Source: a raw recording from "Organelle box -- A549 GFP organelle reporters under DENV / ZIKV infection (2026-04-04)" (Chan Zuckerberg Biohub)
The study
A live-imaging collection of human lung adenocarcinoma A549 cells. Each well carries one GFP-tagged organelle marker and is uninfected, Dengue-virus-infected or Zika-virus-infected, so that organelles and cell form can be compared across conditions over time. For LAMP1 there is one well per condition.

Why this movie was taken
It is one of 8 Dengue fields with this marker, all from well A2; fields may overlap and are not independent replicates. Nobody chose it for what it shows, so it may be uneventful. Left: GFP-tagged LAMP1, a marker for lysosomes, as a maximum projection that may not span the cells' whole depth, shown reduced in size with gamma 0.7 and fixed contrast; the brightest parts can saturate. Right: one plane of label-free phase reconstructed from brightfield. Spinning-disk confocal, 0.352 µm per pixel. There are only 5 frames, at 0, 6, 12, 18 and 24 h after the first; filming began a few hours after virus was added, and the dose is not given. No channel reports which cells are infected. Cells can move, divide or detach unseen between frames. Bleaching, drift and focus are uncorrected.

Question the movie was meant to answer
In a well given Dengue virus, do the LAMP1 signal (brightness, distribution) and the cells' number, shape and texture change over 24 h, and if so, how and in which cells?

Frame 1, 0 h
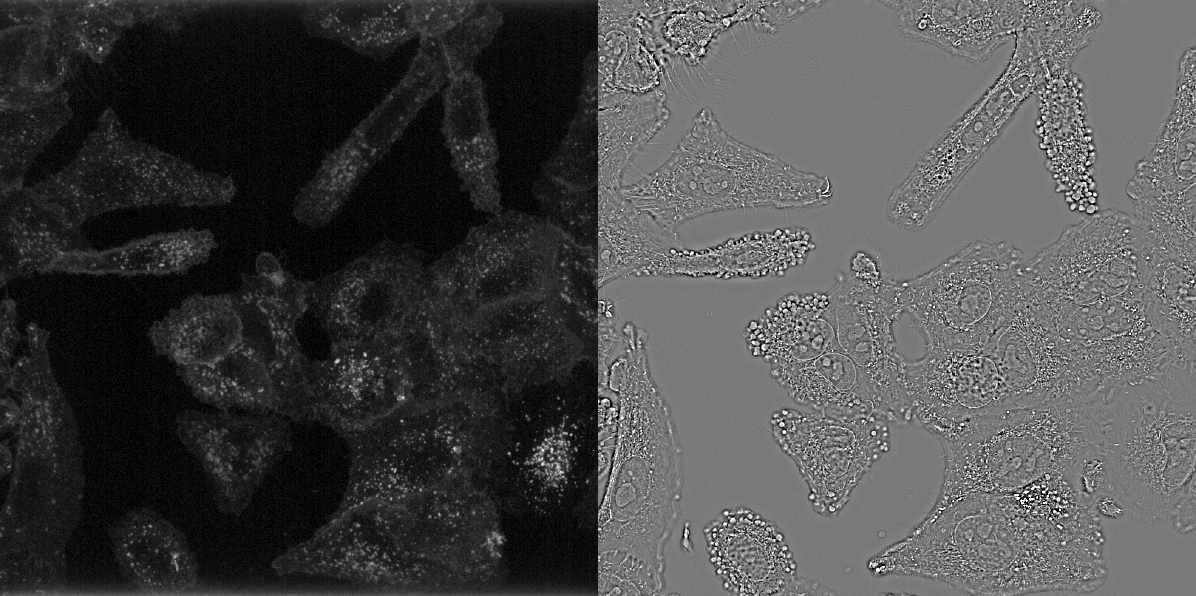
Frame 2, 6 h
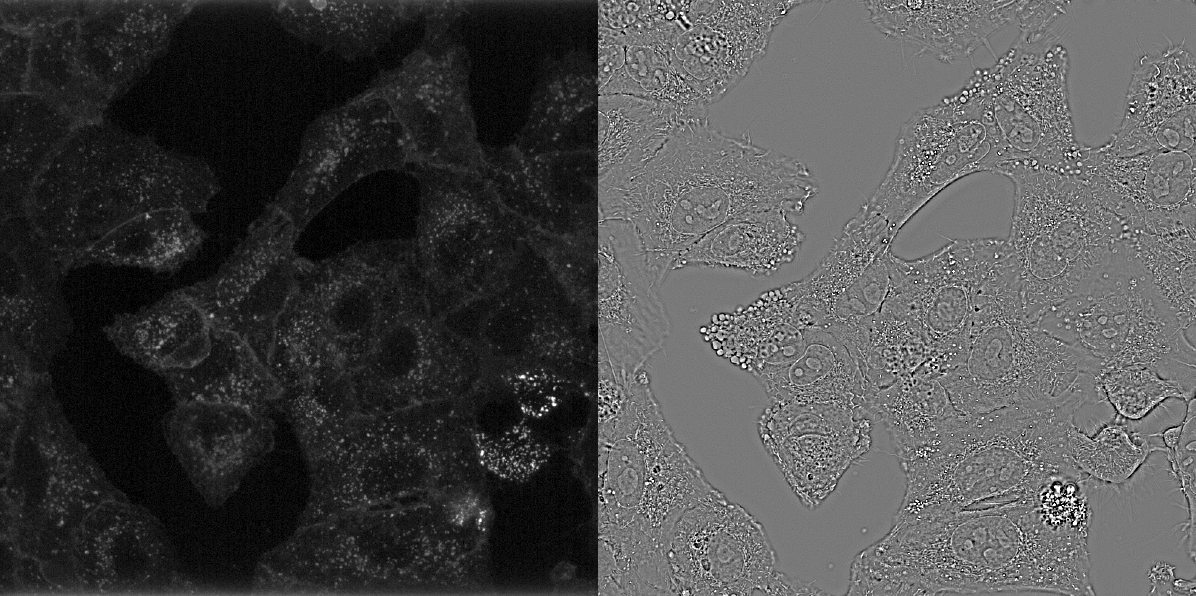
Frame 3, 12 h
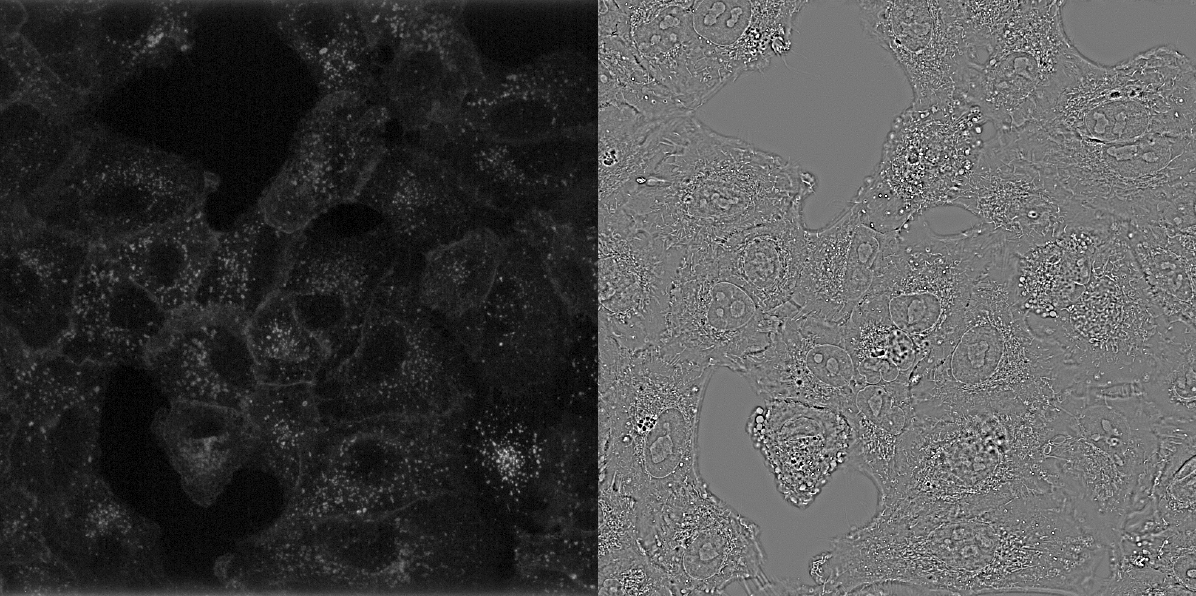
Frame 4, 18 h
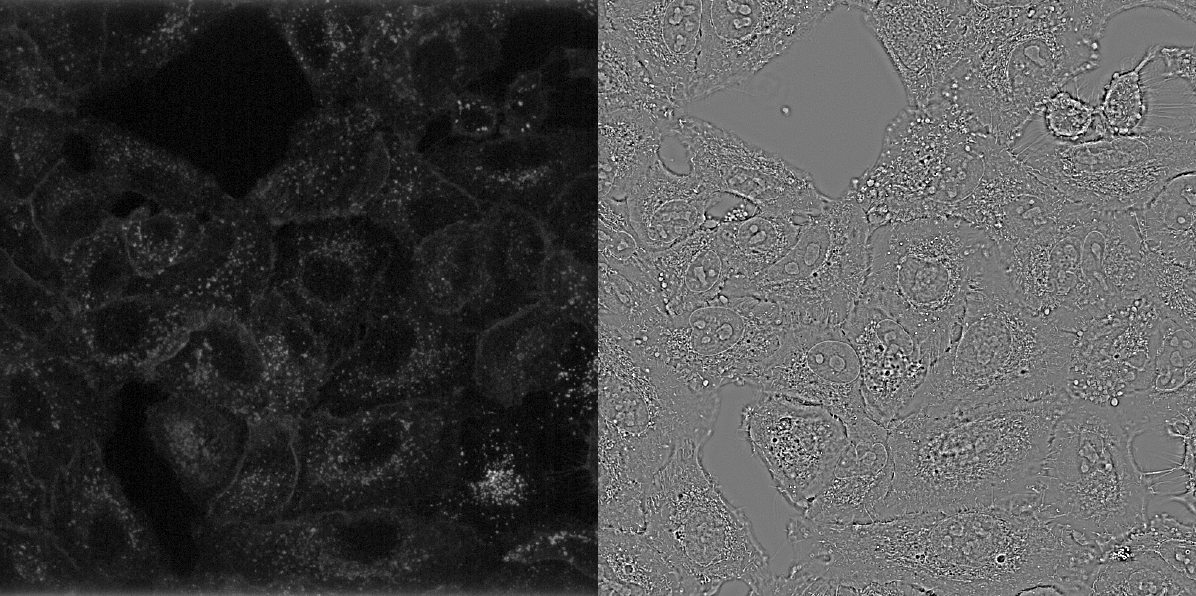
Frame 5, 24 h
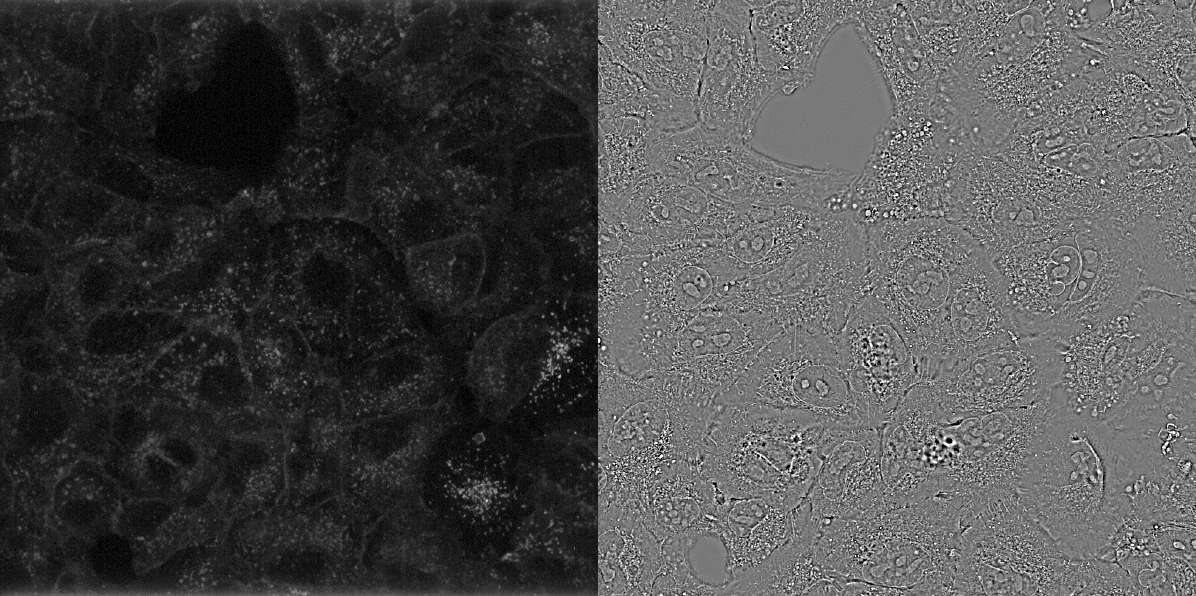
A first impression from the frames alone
A rare LAMP1 state: intense puncta, almost no haze, collapsed into a juxtanuclear cluster. Seen: one or two cells carry far brighter puncta than their neighbours, yet their cytoplasm is darker than the surrounding cells. The puncta form a dense cluster at 0 h, fill two compact cells at 6 h, and form a radiating cluster from 12 to 24 h. Known: newly made LAMP1 passing through the Golgi and plasma membrane gives haze, and perinuclear clustering reflects dynein-driven transport in starvation or stress. Inference: bright lysosomes without a secretory pool suggest LAMP1 synthesis has stopped while old, stable LAMP1 persists, or the signal is lipofuscin-like autofluorescence in an older cell. A translation shutoff, whether viral or stress-related, would also give this pattern, but nothing marks infection.

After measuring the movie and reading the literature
Rare bright-lysosome cells divide, and daughters stay bright
A few cells in the two virus-treated wells glow brightly in their lysosomes and are dim elsewhere; all three apparent divisions gave two bright daughters, so the cells are probably not shut down, but why they look this way is untested.

What cannot be tested comes first: nothing marks infection, one channel cannot tell GFP from autofluorescence, and clonality cannot be read from images.

The first reader saw something real. One cell of the Dengue field carries lysosomal puncta two to four times brighter than its neighbours', in a cytoplasm only slightly above cell-free background (about 5 units, neighbours 10-16, gaps about 3). Saturation is negligible. The tight cluster is not constant: at 6 h the puncta fill two compact cells.

Those two cells look like new daughters, facing and rounded, with retraction fibres, where one cell stood at 0 h; one is flat again by 12 h. In a Zika field three such cells were seen. Two divide: one becomes two by 12 h, the other shows two phase-round bodies at 18 h and two flat cells at 24 h. So 3 of 3 apparent divisions gave two bright daughters. The third Zika cell rounded at 6 h and was lost by 12 h. Six-hour gaps mean that every division is inferred.

This argues against cells that have stopped making protein. Dengue does repress translation in A549, but in one A549 study arrest came late with DENV4 and was absent with Zika. Here the state exists at the first frame and its bearers divide. In the Zika field the first family's punctate light rises from 65k to 111k, mostly after 12 h. In the Dengue family it falls from 82k to 65k, although the field reference falls more. The rise is thus one family of two measured, and projection depth changes as cells round.

I prefer pre-existing variation of the reporter line, perhaps a minor clone, about 55%. Passive sharing of lysosomes would make daughters look alike after a single division, so heritability is not shown. The controls are not clean: clear cases stand only in the virus wells, and one uninfected cell passes the ring screen at the low end of the Dengue range (10.0, haze 6.3), with intermediates elsewhere. A continuum, autofluorescence or an infection effect therefore remain possible. DENV_4 is the same area and adds no repeat.

The nearest opened papers concern translation arrest, lysosome inheritance and LAMP1 sorting; none describes these cells. What is left as new is a description in two areas.

Decisive tests: a second emission channel, the untagged parent line, LAMP1 antibody against GFP, a virus stain, a translation label, and counts in all fields. Meanwhile such cells should be scored separately, since one or two can dominate a field's puncta measure.

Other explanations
Rivals overlap. (a) Viral or stress translation shutoff with old LAMP1 left: about 8%. For: dengue represses host translation in A549; the DENV_1 sum does not rise. Against: present at 0 h, 3 of 3 divisions, rising sum in ZIKV_1, and one study found arrest late with DENV4 and not ZIKV. A translation label was not available. (b) Autofluorescent lysosomes in GFP-poor dividing cells: about 20%. For: haze near gap level in DENV_1, no outline seen at high gain. One channel cannot exclude it. (c) Infection-induced lysosome growth without arrest: about 12%. For: clear cases only in virus wells (2 areas against about 2 control areas, one well each). Against: present at 0 h, neighbours normal, cells in families. (d) Tail of a continuum, no separate state: about 25%, overlaps the preferred reading. For: intermediates in ZIKV_1 (113,407), UN1 (150,504; 9.5, haze 8.8) and UN5 (318,431; 10.0, haze 6.3). (e) Projection or flatness as the whole cause: below 5%; the rounded 6 h pair is still bright and dim between puncta. (f) Dying cells: 1 of 4 founders rounded and vanished, so death or detachment may end some of these cells; it does not fit the dividing ones.

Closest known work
Nearest opened: PMC10653888 (passages): A549; DENV4 but not ZIKV gives PKR-dependent, late translation arrest. Same cells and viruses as the proposed cause; no lysosomes or divisions followed. PMC5225315 (passages): dengue represses host translation, in A549 by polysomes and in single Huh7 cells by puromycin; no LAMP1. PMC8836802 (passages): LAMP1 vesicles pass to daughters in human neural stem cells, sometimes unequally. Same theme of inheritance; here A549, with 45k and 38k in the DENV_1 pair. PMC13193097 (passages): new LAMP1 reaches lysosomes mostly through the plasma membrane in HeLa, and sorting defects change the surface share; no spontaneous rare cells. PMC13307960: abstract only, heritable single-cell expression states. Left as new: only the description of rare bright-puncta, dim-haze LAMP1-GFP A549 cells that divide; not claimed as a mechanism.

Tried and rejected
First screen: haze axis contaminated by puncta glow, so it made controls look cleaner (none above 4.3) than the later ring screen, which lets one UN5 cell through. First ZIKV_1 sums (69k to 109k) used circles that clipped the lower edge or took in neighbours; replaced by hand-drawn masks, which kept the trend. The second ZIKV_1 family's rise (37k, 64k, 66k) is not used because the cell lies on the image edge. Could the processing create this? Maximum projection discards depth and exaggerates puncta, and rounding brings more lysosomes into the imaged depth, so sums across a division are uncertain; gamma was inverted; clipping makes bright sums too low (9-147 clipped pixels, ZIKV_1 region); 6 h sampling leaves every division inferred. Projection alone does not explain dim cytoplasm beside normal neighbours in the same image. Only 5 other movies were opened; the other Dengue, Zika and uninfected fields were not seen. Bleaching: field reference falls 1.77 to 0.78 in DENV_1 and stays at about 1.8 in ZIKV_1, though cell density also changes in it.

